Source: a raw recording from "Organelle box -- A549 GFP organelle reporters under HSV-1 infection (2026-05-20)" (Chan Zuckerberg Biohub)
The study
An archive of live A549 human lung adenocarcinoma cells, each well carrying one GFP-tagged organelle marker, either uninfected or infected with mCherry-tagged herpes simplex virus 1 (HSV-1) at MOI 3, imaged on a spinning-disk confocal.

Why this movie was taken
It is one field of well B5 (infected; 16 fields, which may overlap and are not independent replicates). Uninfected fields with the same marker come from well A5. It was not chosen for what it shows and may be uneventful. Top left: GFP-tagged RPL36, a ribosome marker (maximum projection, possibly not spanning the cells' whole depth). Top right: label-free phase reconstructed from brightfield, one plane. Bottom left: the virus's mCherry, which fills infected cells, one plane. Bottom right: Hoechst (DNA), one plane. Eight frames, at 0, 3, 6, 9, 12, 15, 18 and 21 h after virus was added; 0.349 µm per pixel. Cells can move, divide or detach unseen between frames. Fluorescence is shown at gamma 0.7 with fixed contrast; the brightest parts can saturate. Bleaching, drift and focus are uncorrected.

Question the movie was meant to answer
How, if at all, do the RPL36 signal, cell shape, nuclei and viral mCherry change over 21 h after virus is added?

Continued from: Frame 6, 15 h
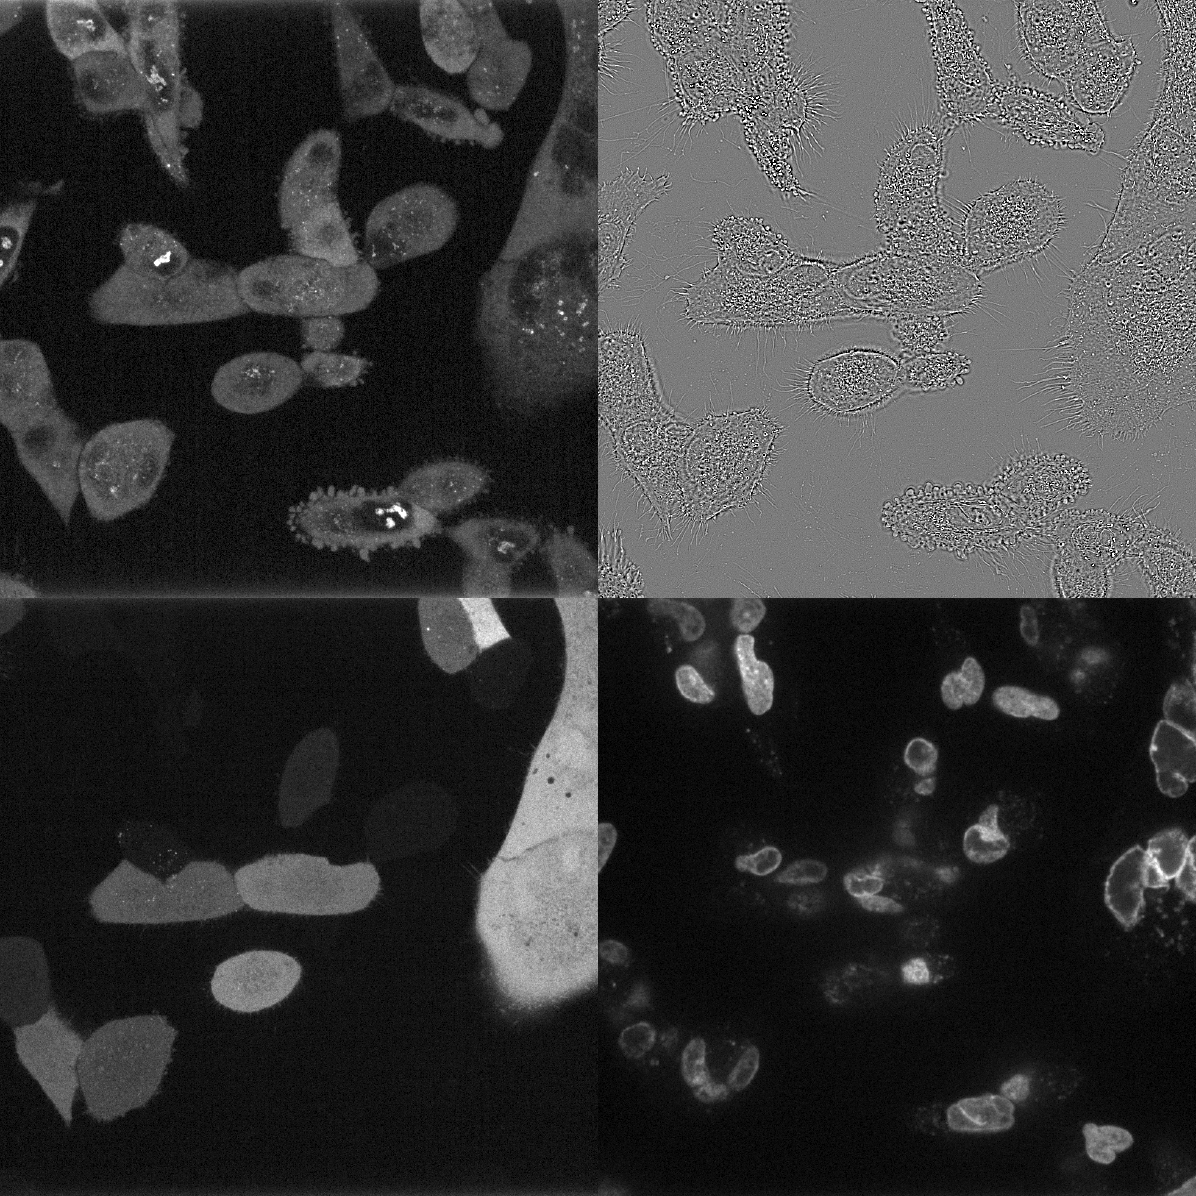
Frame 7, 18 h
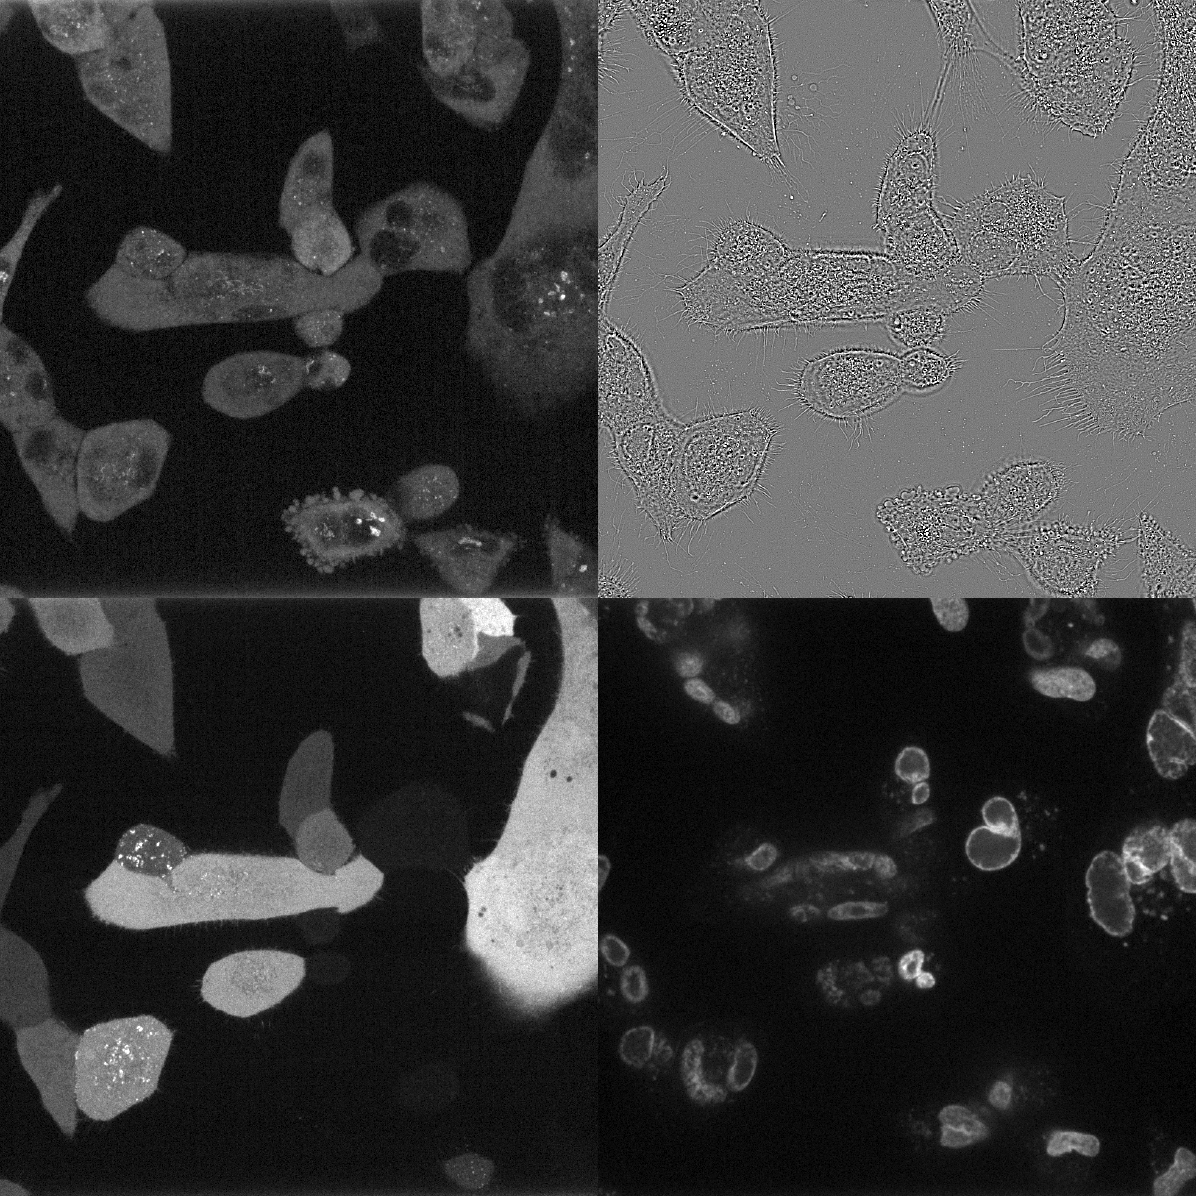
Infected cells are now very probably fusing into syncytia. The two central mCherry-positive neighbours, which differed about 1.5-fold across a clear boundary at 15 h, have become one body of similar footprint with nearly even mCherry and RPL36, straight taut edges and several mottled nuclei near its middle. In other work HSV-1 glycoproteins gB, gD and gH/gL at the cell surface drive such fusion (PMC10144430); overlap is less likely here. Fusion is selective, since other touching cells keep sharp mCherry differences. The large right-hand cells are less decisive: the dark seam is no longer distinct, but the lower cell has become slightly brighter than the upper across the old border, so separate cells with similar expression fit better than one mixed cytoplasm.

Expression is also spreading. The upper-left cells turned positive and now have smoother edges. The small cell above the central pair rounded up, gained mCherry with bright puncta of unknown nature, and lost its bright RPL36-filled nucleolus; the rounded lower-left cell has filled with similar mCherry puncta. The cell right of centre has rounded, hollow, rim-bright nuclei yet barely any mCherry, so weak reporter does not exclude advanced infection. The blebbed mCherry-negative cell still retains bright RPL36 foci.

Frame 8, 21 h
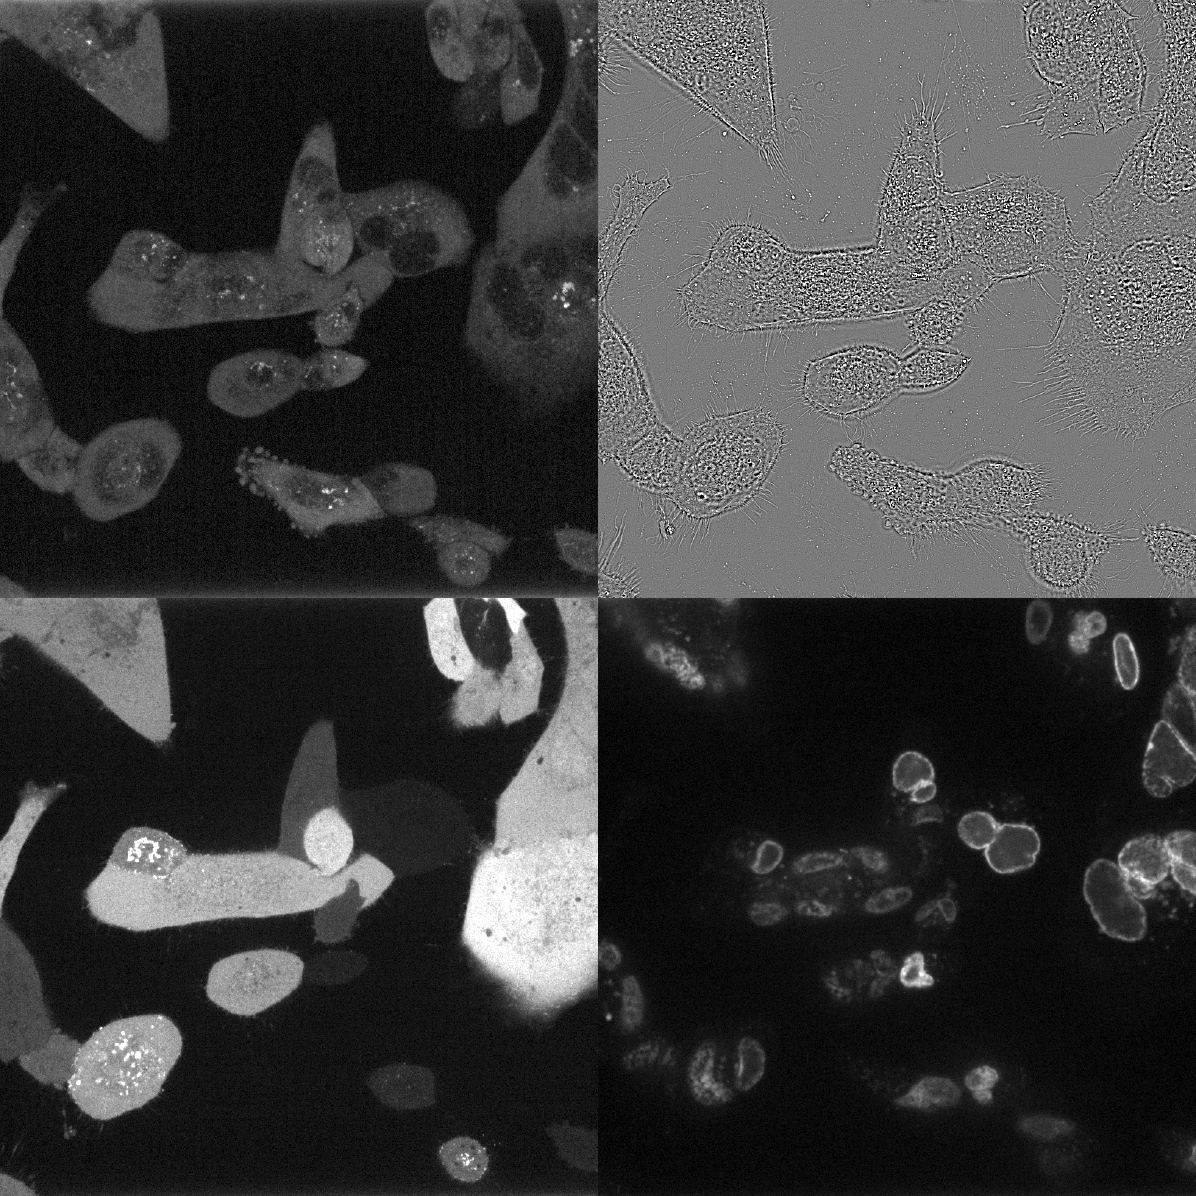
Infection is still advancing and fusion looks selective. The two upper-left neighbours, which differed in mCherry about 1.6-fold at 18 h, now form one evenly labelled, straight-edged body with no border in RPL36 or phase, probably a second syncytium. The central syncytium keeps its even mCherry and now shows several separate, mottled nuclei around its middle. The two large right-hand cells instead diverge: the lower keeps gaining mCherry while the upper has levelled off, leaving a sharp step at their border, as two unfused cells would.

The oval cell pressed against the syncytium brightened past it behind a clear border, so its own expression fits better than cytoplasmic mixing. In the small cell at the syncytium's other end, mCherry puncta have gathered into bright clumps near the nucleus, and the lower-left cell holds larger puncta too, perhaps aggregates or viral assemblies.

Large RPL36-bright nucleoli are now rare, whereas uninfected cells keep theirs at this age. Cytoplasmic RPL36 persists but is dimmer than in uninfected cells, which would fit the loss of ribosomal subunits reported in HSV-1 infection (PMC12204162), though changed cell shape could contribute. The bright foci left in the lower right-hand cell are clustered beside its hollow nuclei, so they are not surviving nucleoli. The mCherry-negative blebbed cell has elongated, with blebs mostly at one end and smaller RPL36 foci, so it survives its blebbing for now. Positive cells retain mCherry with no clear lysis, but cell cover is only about 36% of the field, so cells have shrunk and some have probably detached or left it unseen.

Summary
RPL36 joins pre-60S ribosomal particles in the nucleolus, and the exported subunits translate both host mRNA and all HSV-1 proteins. At 0 h the A549 cells form a nearly confluent sheet with RPL36-rich nucleoli, RPL36-filled cytoplasm and no viral mCherry. By 3–6 h the sheet has rearranged around its gap; many nucleoli stand out against dimmer cytoplasm, but uninfected cells show much the same. By 9 h cells have retracted, leaving thin fibres across wide gaps, and a few express mCherry. At 12 h many mCherry-negative cells are blebbed. Cell cover falls from about 91% to 36% of the field by 21 h, by retraction and probably some unseen detachment. From 12 to 21 h mCherry appears in more cells and strengthens. Large RPL36-rich nucleoli become rare and many nuclei turn hollow with DNA at the rim, probably because viral replication compartments displace chromatin. Two central neighbours very probably fused between 15 and 18 h, and an upper-left pair probably by 21 h; the large right-hand pair stayed distinct. Cytoplasmic RPL36 persists but dims, and positive cells show no clear lysis.

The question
Largely. RPL36 nucleolar signals keep their contrast through 9 h and are then lost in most cells between 12 and 21 h, mainly where mCherry appears; uninfected cells keep bright nucleoli throughout. Cytoplasmic RPL36 dims early as in uninfected cells, and later further than in them. Cells are spread at 0 h, retracted and often blebbed at 12 h, and rounded, smoother or merged by 21 h, while uninfected sheets stay spread and fill their gaps. Nuclei change from textured ovals at 0 h to lobed at 12 h and often rim-bright at 15–21 h. mCherry is absent through 6 h, first visible at 9 h and widespread but uneven at 21 h. Retraction, late nucleolar loss and rim-bright nuclei can therefore be tied to the infected well, not always to a cell's own mCherry. Few fields from one well per condition, bleaching, focus and single-plane Hoechst still limit intensity comparisons.

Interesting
1. Retraction and blebbing occur in mCherry-negative cells of the infected well, while strongly positive cells are often smoother and uninfected sheets do not retract. Contractility may rise early in infection, or through signals from infected neighbours, and relax later. The sequence is fairly clear, its cause uncertain. Test: image more often, stain an immediate-early protein in retracting cells, and inhibit ROCK or myosin.

2. The cell right of centre has rounded, rim-bright nuclei at 21 h but very weak mCherry. Viral DNA replication may be uncoupled from reporter output, or the reporter may be lost or delayed. The mismatch is clear, the explanation a guess. Test: stain ICP4, ICP8 and a late protein, and block viral DNA synthesis.

3. Fusion seems selective: some neighbours merge while others keep sharp mCherry differences, and the large right-hand pair nearly matched at 15–18 h without fusing. Local surface glycoprotein levels or contact quality could decide. Central fusion is very probable; the rule is unknown. Test: mix two cytoplasmic dyes, add a membrane marker, stain gB and gD, and block gD or gH/gL.

